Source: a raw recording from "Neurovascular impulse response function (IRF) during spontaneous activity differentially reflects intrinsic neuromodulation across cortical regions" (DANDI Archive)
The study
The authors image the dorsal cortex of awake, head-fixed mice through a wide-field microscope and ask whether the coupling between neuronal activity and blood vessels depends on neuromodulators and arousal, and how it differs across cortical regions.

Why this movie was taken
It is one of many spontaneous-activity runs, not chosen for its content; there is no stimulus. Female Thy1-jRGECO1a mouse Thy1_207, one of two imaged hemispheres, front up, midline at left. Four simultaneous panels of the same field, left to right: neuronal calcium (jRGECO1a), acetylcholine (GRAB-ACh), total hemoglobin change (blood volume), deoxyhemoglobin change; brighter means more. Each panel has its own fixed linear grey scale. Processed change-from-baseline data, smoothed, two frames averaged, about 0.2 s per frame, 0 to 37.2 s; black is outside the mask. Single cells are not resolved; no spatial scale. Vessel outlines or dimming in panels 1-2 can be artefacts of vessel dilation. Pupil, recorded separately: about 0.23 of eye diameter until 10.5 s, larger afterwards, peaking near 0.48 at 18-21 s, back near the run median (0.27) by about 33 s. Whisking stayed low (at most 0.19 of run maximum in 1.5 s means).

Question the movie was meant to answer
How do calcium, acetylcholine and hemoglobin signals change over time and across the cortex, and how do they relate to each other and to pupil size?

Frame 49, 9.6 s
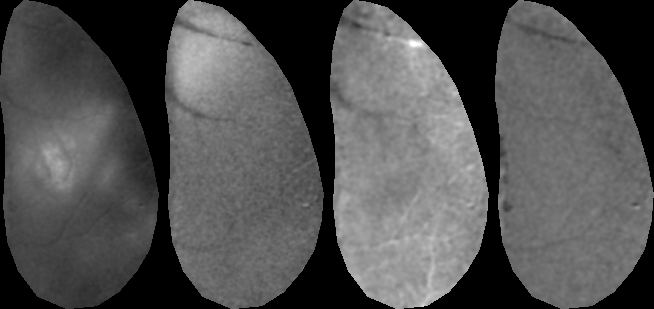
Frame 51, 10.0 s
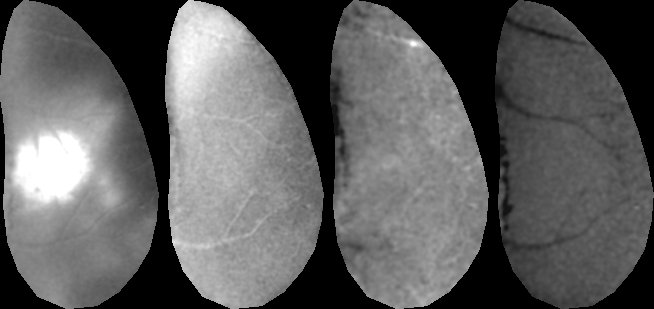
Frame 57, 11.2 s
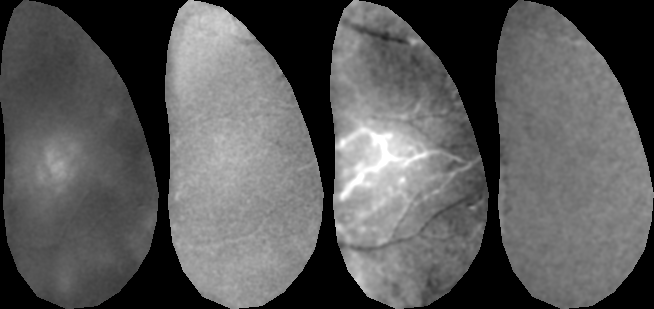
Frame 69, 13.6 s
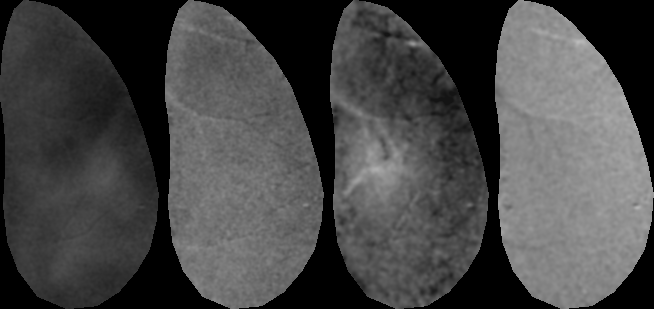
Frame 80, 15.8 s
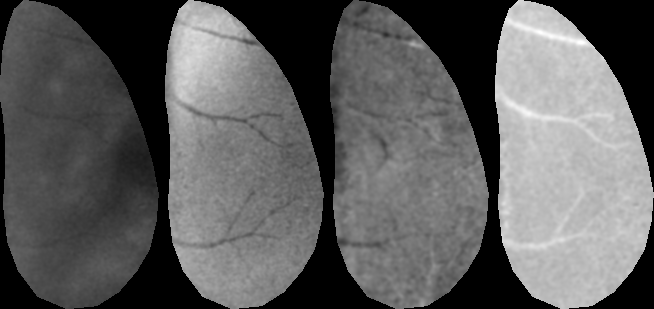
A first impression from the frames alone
A beaded loss of hemoglobin at the midline marks burst onsets and may precede some medial bursts. Seen: a chain of dark beads appears along the midline in the deoxyhemoglobin map at 9.6-10.6, 12.6, 16.6-18.0, 25.6-26.4 and 30.6 s, with matching midline loss of total hemoglobin in several frames. It is present at 16.6 s as the medial burst starts and at 25.6 s before that episode's strongest medial calcium at 26.6 s. It is largely gone by 19.0-20.0 s although medial neurons still fire, so it tracks onsets better than activity level. Established: large draining veins empty at movement onset in other mice (PMC11931294). Inference: a brief trunk or abdominal contraction could move the brain or shift venous pressure. Hindlimb or trunk cortex would then fire with or after it, which could also explain the very fast hemisphere-wide swings. This could serve as a body-movement readout that whisking misses.

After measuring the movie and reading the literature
Midline blood volume dips with bursts, without leading
In two of the three mice that could be tested, blood volume at the brain's midline dipped for about half a second within a fifth of a second of most sudden rises in acetylcholine (26 of 29) or nerve-cell activity (23 of 31), not measurably before them, while the striking dark beads are a different, mainly oxygenation, signal.

What could not be tested comes first: no body-movement or breathing trace and no raw frames were available, so the proposed cause, a trunk contraction, is untested. The claim that the midline change comes before bursts was testable and is not supported.

The dark beads are real. They return in the same places in five episodes of this movie (map correlations 0.89-0.97). But they are not lost blood: in those pixels deoxyhemoglobin drops by about 7 uM while total hemoglobin hardly changes. Deoxyhemoglobin falls over the whole hemisphere at most of the same times (bead correlation 0.77). This global account is incomplete: 16 of 52 bead frames lack a global fall, notably 24.6-25.2 s, and at 20 s the beads remain while lateral veins do not darken. Intact bone and a hand-drawn mask beside the sinus may supply the beaded shape; that is inferred, and an edge or motion contribution remains possible, especially as a displacement proxy explains 32-43% of the bead trace in this mouse.

A separate signal is a true dip in total hemoglobin, in different pixels (22 shared). I tested it with triggers that do not use hemoglobin maps. In four runs from two mice it fell at 26 of 29 acetylcholine onsets and 23 of 31 medial calcium onsets, and fell more than the opposite mask edge in 26 of 29 and 25 of 31. It lasts roughly 0.2-0.6 s and its maps run from the midline into draining veins. Against this: one run is not significant for calcium (6 of 10), whole-field calcium onsets give 9 of 13 with no significant run, a third mouse shows no dip (2 of 5, 2 of 6), and of 17 dips only 5 come with a clear medial calcium rise and 8 with acetylcholine. In this movie part of the loss also persists at 20 s. So the dip often accompanies bursts but does not specifically mark them.

Timing: the dip begins in the same 0.2 s frame as the trigger, and the pre-onset bead test is null in six of six movies. Half-rise times put beads 0.10-0.28 s before medial calcium in four events and 0.83 s in a slow ramp, but threshold crossings in the two strong bursts differ by at most 0.10 s and hemisphere-wide deoxyhemoglobin is usually earlier.

The nearest opened paper, PMC11931294, reports the same kind of fast volume loss in large draining veins at running onset, without neural recording. What is left as new is the simultaneous calcium and acetylcholine in two mice with little whisking.

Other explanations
1. Edge or motion artefact (about 30%, for beads or dip). FOR: location at a hand-drawn edge beside bone; displacement proxy explains 32% of bead variance in main and 43% in rec_16123982, more than global HbR does there (29%). AGAINST: proxy swings and vessel relief at 6-8 s with little bead change, edge pattern then correlates 0.13-0.40 with beads; the opposite mask edge dips less; drop maps follow draining veins inward. Vertical movement untested.
2. Venous emptying as the cause of the HbR beads (about 10%). AGAINST: no HbT fall in bead pixels.
3. Breathing-related oxygenation driving the global HbR swing: published for locomotion; untested here.
4. Local neurovascular response (about 5%). AGAINST: HbR falls everywhere at or before calcium onset; arterial HbT rises about 1 s later.
5. Optical crosstalk or hemoglobin-correction residue. ACh is corrected with these hemoglobin signals, so the ACh-triggered counts are not fully independent; the red calcium trigger gives the weaker 23/31. Cannot be excluded.

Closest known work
Nearest: PMC11931294 (opened). Same: fast early HbT fall in large draining veins beside the sagittal sinus at movement onset in awake head-fixed mice (2343 locomotion events, 40 mice). Differs: triggered on running, no neural recording, and it calls for simultaneous calcium imaging. Left as new: simultaneous calcium and ACh, two mice with low reported whisking.
PMC4181491 (opened): most dural vessels constrict during locomotion (-11%); no neurons.
PMC6893036 (passages): locomotion raises cortical oxygenation globally, linked to respiration; matches the global HbR fall, no beads.
PMC11177117 (passages): same instrument.
PMC9191662 (passages): fast blood-flow imaging; no midline event in passages read.
PMC4922613 (abstract only): global hemodynamic component.

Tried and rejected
- Bead lead over medial calcium: lag 0 in main; after removing global HbR, correlation with later calcium is between -0.11 and +0.05.
- Bead HbR triggered on medial calcium: main n=2 and rec_16123982 n=3, rec_16123966 n=3 (each p<0.001, though 2 of 3 events in rec_16123966 are near zero); rec_16123993 p=0.05, rec_16123991 p=0.09; rec_16124007 opposite sign.
- Drop-triggered averages select on the drop; replaced by independent triggers. Even so, 2 of 4 drops in main (17.6, 19.2 s) come with no calcium or ACh rise, and 2 in rec_16123991 have midline HbT rising on the wider mean.
- Midline-minus-lateral HbT could be negative only because lateral HbT rises; so absolute midline values and the opposite edge are given.
- HbT edge index at rows 165-185 is contaminated by an artery in its reference; its SD values are not used.
- rec_16124007 excluded: midline lines ruler-straight.
- Source data handling: two-frame averaging (0.2 s) limits timing and cannot create a dip at onsets, but 1.5 px smoothing at a black mask edge and per-pixel baseline division beside bone could exaggerate edge amplitude. Clips are excerpts from the half of each run with most pupil change, so counts overrepresent arousal. Hemoglobin temporal filtering that might fake an early onset cannot be ruled out. Clipping affects about 0.2% of pixels, including the deepest values at 17-18 s.
- Circular-shift p values are uncorrected for several triggers and movies.

